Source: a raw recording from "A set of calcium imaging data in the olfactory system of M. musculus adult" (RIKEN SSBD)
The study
In vivo two-photon GCaMP imaging (variant not recorded) of sensory neuron cell bodies, their axon terminals in olfactory bulb glomeruli, and mitral/tufted cells, comparing activity during nasal airflow (natural breathing, artificial sniffing or continuous flow) and during odors at several dilutions.

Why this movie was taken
It is one recording from a series pairing periodic with continuous airflow. By its caption this is the periodic case, one artificial sniff per 0.6 s (about 5-6 frames), with benzaldehyde 1:10000. Odor, dilution and airflow are inferred from file labels; the name shown does not itself state the airflow. Mitral/tufted dendrites in glomeruli are inferred; no structure is labelled. Both panels show the same 509 x 24 µm strip, 0.66 µm per pixel. Top (gray): fluorescence, fixed contrast. Bottom: dF/F against the mean of 41-46 s, blurred 4 µm: black no change, red +30%, yellow +80%, white +150% or more, blue -25%, cyan -50%. 188 frames, 0.106 s apart, each the mean of 3 scans, cover 41.0-60.8 s of a 315 s recording. Odor onset, first of six, is inferred at about 48 s; no stimulus or breathing trace exists. No motion or bleaching correction; detector offset not subtracted.

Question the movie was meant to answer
Does fluorescence change with the airflow pulses or around the inferred odor time, and if so where, when and in which direction?

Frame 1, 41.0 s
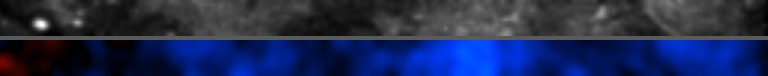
The strip probably crosses several glomeruli of the olfactory bulb. In each one, axons of sensory neurons sharing one receptor type excite the apical dendrites of mitral and tufted cells, while periglomerular and short-axon cells shape the exchange, largely through inhibition. Broad, mottled, moderately fluorescent territories separated by darker gaps fit dendritic tufts, and the compact bright spot near one end could be a small cell body or dendrite cut in cross-section. GCaMP brightens as calcium enters active dendrites, but it smooths over individual spikes.

In other work, airflow alone can drive sensory neurons, partly through their mechanical sensitivity [PMC7378796], so mitral/tufted cells can follow the sniff before any odor arrives. The experiment asks whether pulses every 0.6 s impose such a rhythm here, and how benzaldehyde changes it.

No odor is expected yet. Calcium is now below its 41-46 s average in all the presumed tufts, by roughly 15-30% across the central one and 10-15% in its neighbours, while the dim area at the bright-spot end is close to average. Since that average includes this moment, the dip suggests that the tufts fluctuate at rest; it is not evidence of inhibition. A trough between sniffs would explain it, but so could slow drift or tissue movement, and one frame cannot decide.

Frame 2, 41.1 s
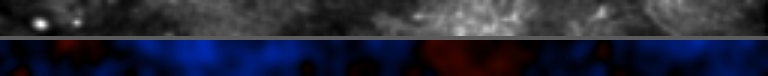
Calcium has probably just entered the dendrites of the central presumed tuft. Its fluorescence jumps from roughly 23% below its 41-46 s average to slightly above it within one 0.1 s frame, and the whole mottled territory brightens together. A near-synchronous burst in the mitral/tufted cells sharing that glomerulus would do this, as sensory axons release glutamate and depolarization opens calcium channels in the dendrites. Decay is usually slower than this rise, because calcium must be cleared and GCaMP must release it.

The rise is strongest there but not exclusive: the broad tuft nearer the bright-spot end has hardly changed, about 11% below average, while the tuft at the opposite end has already recovered about half of its deficit and still sits about 7% below. That fits glomeruli differing in airflow sensitivity or phase, as reported elsewhere. The speed makes slow drift an unlikely cause of the central dip. The bright spot holds its place, arguing against a large sideways shift, though not movement in depth. With no odor expected, an airflow pulse is a plausible trigger, but only recurrence about every 0.6 s would support it.

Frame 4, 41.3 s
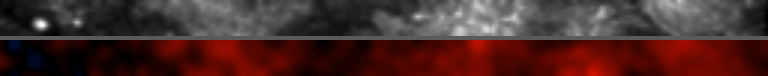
Calcium is now rising across all the presumed tufts, not just the central one. The broad tuft nearer the bright-spot end and the tuft at the opposite end go from about 10% below their 41-46 s average to 12-15% above it in two frames. The central tuft leads by roughly one frame, is strongest at 41.2 s, near +17%, and already eases slightly by 41.3 s, while its neighbours keep climbing. The contrast I noted at 41.1 s therefore looks more like a difference in timing than in whether glomeruli respond.

A shared drive, probably one airflow pulse, would recruit the glomeruli together. Small lags could reflect when air reaches each receptor's sensory neurons, how sensitive those neurons are, or how quickly local inhibition curbs the tuft. In other work, mitral and tufted cells lock to different phases of the sniff even without odor [PMC7378796]. The bright spot and nearby dim tissue barely change, which argues against a uniform brightness artifact, though not depth motion. Periodicity remains untested.

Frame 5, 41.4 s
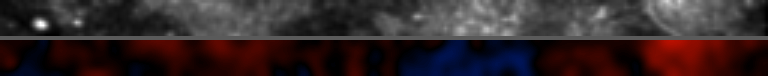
The central tuft is already losing its calcium signal, while the tuft at the opposite end from the bright spot stays near its peak. In one frame the central territory falls from about 13% above its 41-46 s average to about 5% below. Its neighbour between the two drops from about +16% to +5% and the broad tuft near the bright spot eases by half, but the end tuft holds at about +13%, with its brightest part near +20%. The glomerulus that rose first is thus the first to fall, which supports a difference in timing.

Probably sensory input to the central glomerulus has ended, perhaps hastened by periglomerular inhibition, and calcium is being pumped out of the dendrites. The fall, about 18 points in this frame, approaches the speed of the rise, so the slower decay I expected at 41.1 s is not obvious here. That is fast for GCaMP and keeps depth movement as an alternative, although the same fine texture dims in place, arguing against sideways shift.

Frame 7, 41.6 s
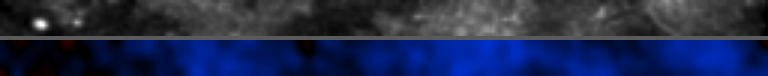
The calcium signal has now ebbed in all the presumed tufts, roughly 0.6 s after the opening trough. The central tuft drops from about 5% below its average to about 20% below in one frame, then recovers slightly. The end tuft falls later, from about +13% through average to roughly -14%, while the broad tuft near the bright spot slides more gently, from about +6% to -11%. The central tuft thus led the rise, led the fall and is first to turn back.

This is what one airflow cycle would look like: sensory axons stop releasing glutamate, dendritic calcium channels close and calcium is cleared before the next pulse. It fits the expected 0.6 s period, but one cycle does not establish a rhythm. The dip needs no active inhibition, because the average includes the peaks.

The staggered order argues against a simple uniform brightness change. Pulsatile depth movement, perhaps uneven across the strip, could still contribute, especially given such rapid falls.

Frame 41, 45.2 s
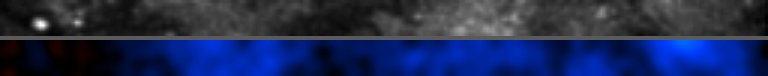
The mitral/tufted tufts are probably following the airflow with a repeating, ordered calcium rhythm, before any odor is expected. Seven cycles have now passed since 41.0 s, each lasting about 0.6 s, and the present trough resembles those at 41.0 and 41.6 s. In the latest cycle the central tuft goes first, from about 20% below its average to above it in one frame. The tuft at the far end peaks next, near +18%, and the broad tuft near the bright spot lags most and reaches only about +9%. The central tuft again falls first and is already recovering while the end tuft bottoms out near -20%.

This recurrence strengthens the case I left open. The end and broad tufts trail the central one by roughly 80-100 ms in most cycles, as if the lag belonged to each glomerulus, perhaps through sensory-neuron sensitivity or local inhibition. Similar swings show little adaptation or drift.

In another recording of this region under continuous airflow, the rhythm is almost gone: about 3% in the central tuft against 19% here. The pulses are therefore tied to the airflow. Depth movement driven by the same pulses is less likely, because fine dendritic texture scales with brightness in place and the bright spot varies by only about 2%, but it is not excluded.

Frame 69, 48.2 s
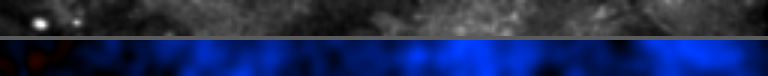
The mitral/tufted tufts still appear paced by airflow, with no clear odor response at the inferred onset near 48 s. The calcium trough at 48.2 s resembles the earlier ones, about 20% below average in the central and end tufts, and nothing stays elevated. Benzaldehyde may not yet have reached the epithelium, may be too dilute, or may not activate these receptors.

The last cycle keeps the central tuft first and the broad tuft near the bright spot last. The central peak, about +21% at 47.8 s, is only slightly above its usual 10-20%. The territory between it and the end tuft reaches about +19%, with parts near +28%, and holds calcium longer, whereas the end tuft reaches only +10% and the broad tuft about +6%, weaker than in earlier cycles. Because this rise began before 48 s and went in opposite directions in neighbouring glomeruli, it probably reflects cycle-to-cycle variation in sensory drive.

The troughs seen at 41.0, 41.6, 45.2 and 48.2 s lie at multiples of about 0.6 s, as a mechanical sniff should produce. Depth movement locked to the same pulses remains possible.

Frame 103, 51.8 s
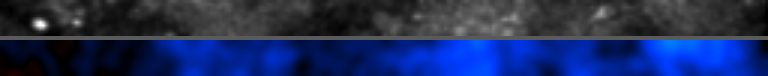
Benzaldehyde probably drives every presumed tuft strongly but briefly in this interval. After one ordinary airflow cycle at 48.4 s, calcium surges across the strip from about 48.9 s. By 49.1-49.2 s it reaches about +70% in the central tuft, +87% in the end tuft and roughly +100% in the broad tuft and the small territory beside the end tuft, several times any earlier pulse. The bright spot stays within a few percent, so brightness did not rise everywhere.

The end tuft, usually behind, now rises with or ahead of the central one. Work elsewhere reports that odors shift the phase of such airflow rhythms [reviewed in PMC12506969]. Calcium dips near 49.4 s without reaching baseline and peaks again near 49.6-49.7 s in the central, end and broad tufts, while the intermediate territory mostly declines. Odor drive may persist across two sniffs, or GCaMP may add closely spaced bursts.

The responses end at different times. The central and end tufts are below average by 50.0 s, but the broad tuft is still near +30% at 50.3 s. Afterwards the rhythm continues with weaker peaks, about +5% centrally and near zero in the end tuft, and somewhat deeper central and end troughs. Receptor adaptation, periglomerular inhibition or calcium-dependent changes in the dendrites could explain this; none is reported directly.

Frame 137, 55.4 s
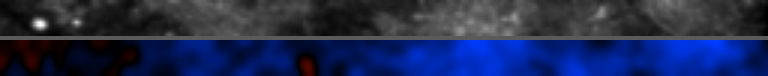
The mitral/tufted tufts keep the roughly 0.6 s rhythm while recovering unevenly from the strong transient at 48.9-50 s. The end tuft's peaks climb from about zero at 51.5-52.8 s to +7-9% by 53.3-55.1 s, still below its pre-odor average of about +15%. The central tuft recovers from +5-9% to about +12%, against +17% before, and its troughs remain near -24%. Gradual recovery over a few seconds is what fading receptor adaptation, waning local inhibition or a slow return of resting dendritic calcium would produce.

The broad tuft near the bright spot does the opposite. Its peaks grow to about +22% at 54.6 and 55.1 s, above its pre-odor average of +12%, and at 55.1-55.2 s it holds calcium for two frames. Lingering odor or reduced inhibition could enhance this glomerulus's sniff response while its neighbours remain depressed, but calcium still falls to about -10% between pulses, so none of the tufts is held active.

The central tuft still leads every cycle and the broad tuft usually lags most. Opposite changes in neighbouring tufts argue against uniform bleaching; a slight tilt in focus could still contribute.

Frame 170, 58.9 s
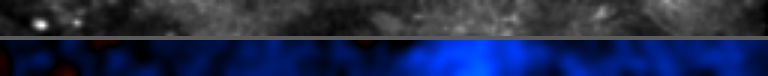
The mitral/tufted tufts are still driven in roughly 0.6 s pulses about 11 s after inferred odor onset, with no sustained odor response in these seconds. The central tuft leads again, rising from about -25% at 58.4 s to +5% within two frames, then falling back to about -23% while the end and broad tufts are only modestly below average.

The broad tuft near the bright spot changes most. Its enhanced pulse persists to 55.7 s, near +24%, then the next one almost fails: at 56.2-56.4 s its calcium only returns to about average while the central tuft and the intermediate territory pulse normally. Later broad peaks are weaker, +6-14%. A sniff that reaches one glomerulus poorly, or inhibition confined to it, would do this; a global pulse failure or uniform movement would not. The end of the enhancement weakens any idea of continuing benzaldehyde drive there.

The end tuft peaks at only +5-8%, below its pre-odor +15%, but its troughs are also a few percent lower, so much of the difference is a downward shift of the whole trace. The central tuft has shifted similarly. Slow bleaching, focus change or lower resting calcium could explain that, without requiring lasting inhibition.

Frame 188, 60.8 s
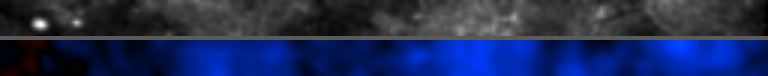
The mitral/tufted tufts complete another three airflow-like cycles, reaching 12-13 s after inferred odor onset, with calcium returning to a trough after each one. In the last cycle the central tuft rises from about -24% to just above its 41-46 s average in one frame, peaks near +9% and is back near -23% by 60.7 s. The broad tuft is still low when the central one rises, then holds about +9% for two frames and reaches its trough as the central tuft begins to recover.

That delay and longer hold probably reflect slower or later sensory input, or weaker local inhibition. The end tuft rises late and reaches about +7% in the last cycle but +13% at 60.0 s, close to its pre-odor +15%, so it can still respond almost fully. The territory beside it peaks at +13-14%, as it did before the odor. Any remaining loss is therefore small and varies between cycles, which gives little support to lasting benzaldehyde-driven inhibition.

The nearly constant bright spot, staggered phases and dendritic texture that brightens in place favor neural pacing, although pulse-locked depth movement cannot be excluded.

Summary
The presumed mitral/tufted tufts followed a rhythm of about 0.6 s before and after the odor, as expected if each airflow pulse excites sensory axons that release glutamate onto them. Before the odor, calcium in the central tuft swung from about 22% below the 41-46 s average to 17% above it, with smaller swings in its neighbours. Outside the odor transient the central tuft led every cycle, and the intermediate, end and broad tufts followed by roughly 65, 80 and 100 ms.

At about 48.9 s calcium surged in all the tufts, reaching by 49.1-49.2 s about +70% in the central, +87% in the end and about +100% in the broad and intermediate tufts. It dipped near 49.4 s without returning to baseline, then peaked again in most tufts near 49.6-49.7 s. Central and end signals were below average by 50.0 s, while the broad tuft stayed high longer. Benzaldehyde probably added strong, brief sensory drive. Central and end peaks were then weak until about 53 s and partly recovered, whereas broad-tuft peaks were enhanced at 53-55.7 s before almost missing a cycle near 56.3 s. Adaptation or local inhibition could explain these changes.

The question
Yes for both, within limits. Fluorescence rises and falls about every 0.6 s in all the presumed tufts. In the continuous-airflow recording of this region that rhythm almost disappears (central amplitude about 3% against 19%), so it is tied to the pulses. Around the inferred odor time fluorescence increases in every tuft at about 48.9-49.9 s, longest in the broad tuft, followed by smaller peaks and slightly deeper troughs in the central and end tufts. The 0.9 s delay is not a physiological latency, because odor onset is itself inferred from signals. Fine texture scales with brightness in place and the bright spot changes only a few percent, so movement is an unlikely main cause, but pulse-locked depth movement is not excluded. Odor identity and airflow come from labels.

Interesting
1. The odor response has two peaks about 0.5-0.6 s apart, which looks like two sniffs. Yet the central and end tufts also show two peaks under continuous airflow, about 0.5-0.6 s apart and starting about 0.2 s earlier. Pulsed odor delivery or circuit feedback may therefore contribute, and the later start here may mean that odor waited for the next pulse. I am confident of the peaks, with low confidence in the cause, from one trial each. Test: record odor with a photoionization detector and airflow pressure, and shift odor onset relative to the pulse.

2. The tufts part ways after the shared surge: central and end peaks shrink for about 3 s, while the broad tuft outlasts them and then pulses more strongly. This could be receptor adaptation, inhibition from periglomerular cells, or slow changes in resting dendritic calcium. Moderate confidence. Test: average all six presentations, image sensory axon terminals alongside the tufts, and block GABA receptors locally.

3. Central lead is highly consistent, but at odor onset the end tuft rises with or ahead of it. Odors are reported to shift the phase of airflow rhythms elsewhere [reviewed in PMC12506969]. High confidence for the lead, low for an odor phase shift, because a large rising signal distorts timing. Test: align many cycles to a pressure trace, image faster, and add a calcium-insensitive marker to exclude movement.

